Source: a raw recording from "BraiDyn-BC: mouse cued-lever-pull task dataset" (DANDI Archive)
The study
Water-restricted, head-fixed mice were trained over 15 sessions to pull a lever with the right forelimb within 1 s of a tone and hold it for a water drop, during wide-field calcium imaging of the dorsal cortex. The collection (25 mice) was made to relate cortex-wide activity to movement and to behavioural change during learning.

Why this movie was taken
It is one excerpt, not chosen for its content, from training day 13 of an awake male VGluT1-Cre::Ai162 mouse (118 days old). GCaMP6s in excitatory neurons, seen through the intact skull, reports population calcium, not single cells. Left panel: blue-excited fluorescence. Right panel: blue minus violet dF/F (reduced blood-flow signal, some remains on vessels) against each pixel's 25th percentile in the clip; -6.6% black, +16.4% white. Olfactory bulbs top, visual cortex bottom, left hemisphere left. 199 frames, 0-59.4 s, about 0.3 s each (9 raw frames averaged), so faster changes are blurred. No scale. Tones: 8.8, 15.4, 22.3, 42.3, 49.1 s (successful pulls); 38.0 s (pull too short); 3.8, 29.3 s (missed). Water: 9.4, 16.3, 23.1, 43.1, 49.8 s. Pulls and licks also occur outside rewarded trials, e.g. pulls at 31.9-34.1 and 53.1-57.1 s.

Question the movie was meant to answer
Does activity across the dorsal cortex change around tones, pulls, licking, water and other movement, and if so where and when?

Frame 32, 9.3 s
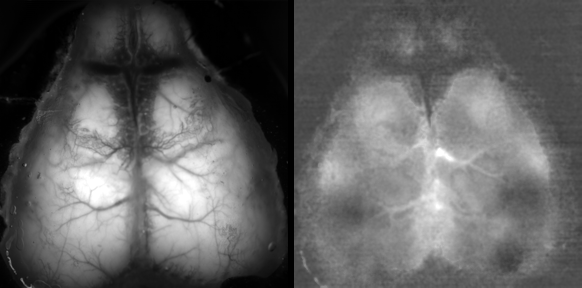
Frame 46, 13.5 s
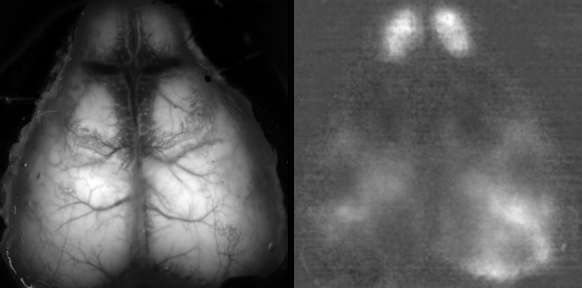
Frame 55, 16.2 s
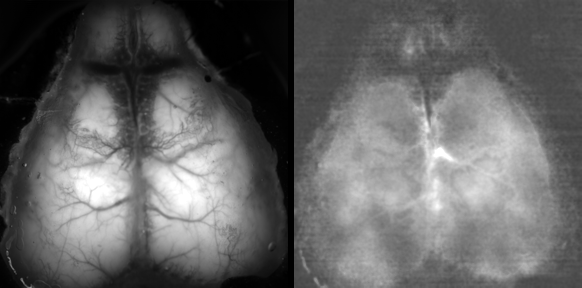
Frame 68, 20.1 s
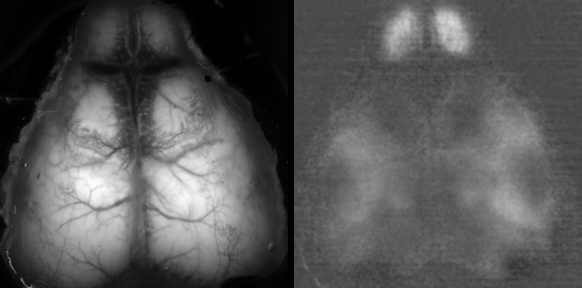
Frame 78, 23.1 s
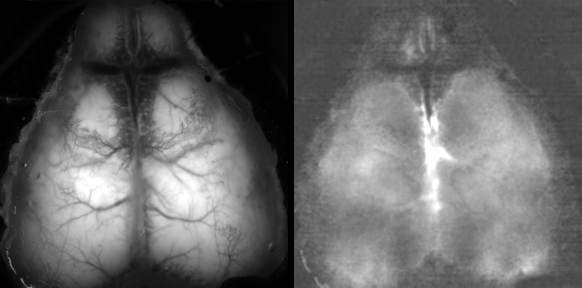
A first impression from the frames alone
Olfactory bulb calcium follows cortex about a second late and is often low before tones. The bulbs stay strong as cortex empties (13.5, 20.1, 26.7, 46.5 s) and lie below baseline shortly before several tones (15.0, 21.9, 28.8, 49.2 s). Their falls are near the fastest GCaMP6s clearance, so the drive probably stops abruptly. The background does not predict any bulb signal in a lever task. Sniffing that outlasts movement is the leading guess. The low bulbs before tones need not be anticipation: tones may be given only after a still period, or the repeating cycle may place them there.

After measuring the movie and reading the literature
Olfactory bulb activity trails cortex during mouse movements
In five one-minute recordings from four mice doing a lever task, the olfactory bulb signal usually came later than the cortex signal around pulls (43 of 52 bouts), while its low level before tones was about the same as in still periods with no tone.

What cannot be tested here comes first: these files hold no breathing, pupil or face signal and no GFP control, and the one rest movie, with a single long movement, shows almost no lag (0-0.3 s). The cause is therefore inferred.

What is seen is timing. When these mice pull the lever, cortex lights up almost at once, while the olfactory bulbs take a small step and keep building. The bulb's centre of activity falls later than cortex in 43 of 52 pull bouts across five task movies from four mice; nine bouts go the other way. In the main movie it is 8 of 8, with best correlation at 1.2 s (0.77 against 0.58 at zero). Elsewhere the best lag is 0.6 to 1.2 s, and one clip (#78) is imprecise. Against pulls and licks in the main movie, cortex peaks at 0.3 s and the bulb at 2.1 s. A leaky filter of cortex fits as well as a delay, and about 40% of the main-movie rise is already present at pull onset, so 'follows' means slower, not a copied signal.

The lag map picks out the bulbs, but not perfectly: paired directly, a lateral patch in the main movie and a visual patch in day 5 lead the bulb by only 0.3 s.

Sideways motion, display and frame averaging do not explain it, and uncorrected blue light shows the same late brightening. Slow indicator clearance is unlikely in mouse #124's task movies, where bulb falls are no slower than cortex, but remains possible in #63, #66 and #78, where they are slower. Clips last one minute, so whole sessions are untested.

The low before tones is mostly the task clock. Tones come 3-4 s after a trial and are postponed by pulls. The bulb is low before 6 of 8 tones in the main movie but 19 of 34 overall; pooled, it sits at -0.62 s.d. before tones and -0.51 in tone-free still periods. The main movie alone disagrees (-1.04 against +0.05), on four frames.

Breathing is the best guess, because sniff bursts in clean air raise whole-bulb fluorescence (PMC3610170). Arousal is nearly as good: the nearest paper, the source itself, says bulb traces match pupil dilation. Bulb tracks the previous two seconds of movement better than the current two in only three of five movies. What is left as new is the measured, mostly bulb-only lag in these five clips. The dataset's face and pupil video could test the cause over whole sessions.

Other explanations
1. Arousal or neuromodulatory/centrifugal drive without changed breathing (about 0.3). For: the source paper says bulb traces closely match pupil dilation, and pupil moved after lever-pull onset in its session. Against, weakly: retrosplenial, auditory and visual areas, which it groups with the bulb, mostly lie at zero lag to cortex here; visual reaches +0.3 s in #124 day 5. Not separable here.
2. Blood flow or over-subtraction of violet (about 0.12). For: vascular signals lag by about a second; violet cannot be isolated in the bulb. Against: uncorrected blue brightens with the same lag, whereas added blood should darken it (inference). Not excluded without GFP.
3. Slower indicator or optical pooling in the bulb (about 0.08 alone). For: a leaky filter fits as well as a shift in most movies and better in #63 and #78; bulb falls are slower than cortex in #63, #66, #78 and rest. Against: bulb falls are no slower than cortex in #124's two task movies.
4. Brain motion or display (<0.03). Against: checks. Depth motion not testable.
5. Anticipation of the tone (about 0.05). For: main-movie tones lower than its 4 matched still frames. Against: pooled match (-0.62 against -0.51) and tone-free troughs, six in #124 day 5 and seven in #63.
6. 'The drive stops abruptly': compatible with the falls, not shown at 0.3 s sampling.

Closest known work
Nearest: PMC12307678 (opened in part, source). Same: pull-linked bulb signal with a pupil-like time course, one session. New here: a lag measured in five clips from four mice, and mostly bulb-only. 
PMC3610170 (opened in part, Blauvelt 2013): head-restrained awake mice; sniff bursts, even in clean air, raise whole-bulb fluorescence from mitral/tufted cells. Same: global bulb rise without odour. Differs: no cortex, lever task or movement. 
PMC7378796 (opened in part): respiration locking in the bulb without odour and by brain state. Differs: sniff-cycle scale, not movement bouts. 
PMC10238096, PMC5883328, PMC11209646 (search openings only): arousal and movement signals across cortex; those openings do not mention the bulb. 
No paper found in the nine searches run measures a bulb-behind-cortex lag in a non-olfactory task.

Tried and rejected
- Derivative cross-correlation peaks at lag 0 in the main movie, #78, #124 day 5 and rest, and at 0.3-0.6 s in #66 and #63: speaks against a pure delay.
- Peak time per bout: bulb later in 38, equal in 6, earlier in 8 of 52, weakest in #66 (6 later, 4 earlier of 11).
- Half-rise/half-fall per bout: noisy; bulb minus cortex medians +0.45 to +1.5 s rise, -0.15 to +0.9 s fall; #63 falls earlier.
- Matched still periods: 4 frames in the main movie, 48 pooled. Frames within a still period are not independent, so no p value is given.
- Pre-tone circular tests: #66 p 0.24, #78 p 0.27, no significant low.
- Recovering violet from the two panels: rejected, damping of dim bulb pixels mixes with it.
- EXCERPTING AND PROCESSING: 60 s clips from 10-30 min sessions, so within-mouse generality is unknown, though clips were not chosen for content. Averaging nine raw frames blurs timing to 0.3 s but treats bulb and cortex alike, so it cannot make a bulb-only lag. The 25th-percentile zero creates some 'below baseline' frames by construction.

